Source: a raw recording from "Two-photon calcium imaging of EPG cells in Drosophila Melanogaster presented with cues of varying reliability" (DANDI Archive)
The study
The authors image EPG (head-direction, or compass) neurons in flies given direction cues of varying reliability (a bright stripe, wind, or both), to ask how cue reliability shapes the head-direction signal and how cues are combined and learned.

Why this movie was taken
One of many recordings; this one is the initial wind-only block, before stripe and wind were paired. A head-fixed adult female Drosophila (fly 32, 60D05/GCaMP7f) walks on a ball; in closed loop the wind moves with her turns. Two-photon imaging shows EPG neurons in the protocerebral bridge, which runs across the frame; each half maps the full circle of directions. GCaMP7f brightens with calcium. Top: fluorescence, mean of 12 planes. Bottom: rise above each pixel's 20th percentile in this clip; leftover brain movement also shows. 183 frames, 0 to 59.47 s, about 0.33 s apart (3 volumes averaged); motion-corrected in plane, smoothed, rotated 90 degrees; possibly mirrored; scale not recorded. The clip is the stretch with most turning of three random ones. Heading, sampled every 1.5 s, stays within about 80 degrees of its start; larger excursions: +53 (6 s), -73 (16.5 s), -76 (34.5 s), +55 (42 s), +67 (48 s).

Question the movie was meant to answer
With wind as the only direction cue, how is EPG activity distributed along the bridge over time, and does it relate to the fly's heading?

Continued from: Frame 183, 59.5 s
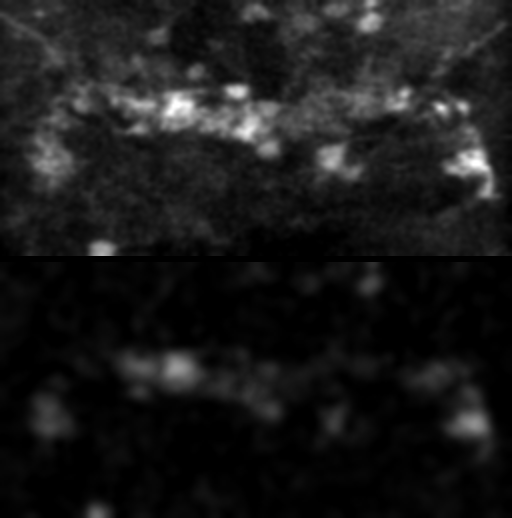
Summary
Each EPG neuron links one ellipsoid body wedge to one bridge glomerulus, so one compass bump appears as two matched calcium peaks, one per half. In other work, recurrent excitation and broad inhibition sustain the bump, P-EN neurons rotate it during turns (PMC5440168), and ring neurons, including R1 for wind (PMC9477501), anchor it.

Here the bump began in the first half's mid-half and inner glomeruli and the second half's lateral end. It stepped forward from about 7 s, reversed briefly at 14 s, and reached a bright forward limit at 16.7 s. It returned by 22 s, drifted about two glomeruli backward by 30 s, losing its form briefly at 24.2, 26.8 and 28.8 s, then swept forward about two thirds of the map between 33.7 and 34.6 s. It stayed forward for six seconds after the fly had turned back, switched to a backward position at 41.8 s, and reached a backward limit near 48.7 s. From 51 s it slid forward while alternating between neighbouring positions, and it ended weak and broad. Both copies moved together almost throughout.

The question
Partly. With wind as the only direction cue, EPG activity was usually a single bump, often broad, shown as matched peaks that wrapped around both halves (15.7, 30.4, 48.4 s). It followed turns: positive turns moved it backward and negative turns forward. Changes of bump and heading between samples correlate at about -0.65 with a gain near one and little lag, better than for any time-shifted heading trace. Clear cases are the turns to -28 (12 s), -73 (16.5 s) and +67 degrees (48 s).

Its offset from heading was not stable. At listed headings between +1 and +16 degrees the bump lay anywhere over about 250 degrees, for example forward at 37.5 s and far backward at 33 s. The offset slipped forward from 7.5 to 10.5 s, backward from 19 to 30 s, and shifted abruptly at 34.6 and 41.8 s, then returned close to its first value from 54 to 57 s. In the same fly's stripe-and-wind recording the bump followed heading with the same direction and gain near one, but a much steadier offset (concentration about 0.86 of 1, against about 0.4 here). So wind in this clip held the bump less firmly than stripe and wind together. Heading was sampled every 1.5 s and calcium lags, so fast turns are missed. Without a no-wind period or a wind jump, weak wind anchoring cannot be separated from imperfect self-motion integration.

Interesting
1. The bump could follow one turn well and then fail to follow the next. After heading went to -76 degrees and back within about 1.5 s, the bump stayed forward until about 41 s. Either P-EN drive cannot integrate so fast a turn, or recurrent excitation held the bump until wind or further turning released it. Confidence in the mismatch is high, in its cause low. Full-rate heading, and the same turns with wind off or wind jumped, would test it.

2. From 51 to 59 s the bump alternated between neighbouring positions, often within a second. The forward limit at 57.2 s and the backward move at 58.5 s match listed turns; the shorter swings do not. They may follow quick side-to-side turning, or two preferred states of the network. Confidence in the alternation is fairly high, in its cause low. Ball rotation at volume rate, and the same analysis in still flies or with P-EN neurons silenced, would separate these.

3. The bump was strongest at the far ends of large excursions (12.4, 16.7, 48.7 s) and weakest while shifting fast (28.8, 34.0, 41.5 s), when activity spread over much of the bridge. GCaMP decay and volume averaging probably explain much of the weakening, but weakened competition could contribute, and position is read less reliably when the bump is weak. At 41 s old and new positions were active together, more like a handover than a rotation. Confidence is moderate in the pattern only. Unaveraged imaging with a faster indicator or voltage sensor, and reduced Delta7 output, would test it.

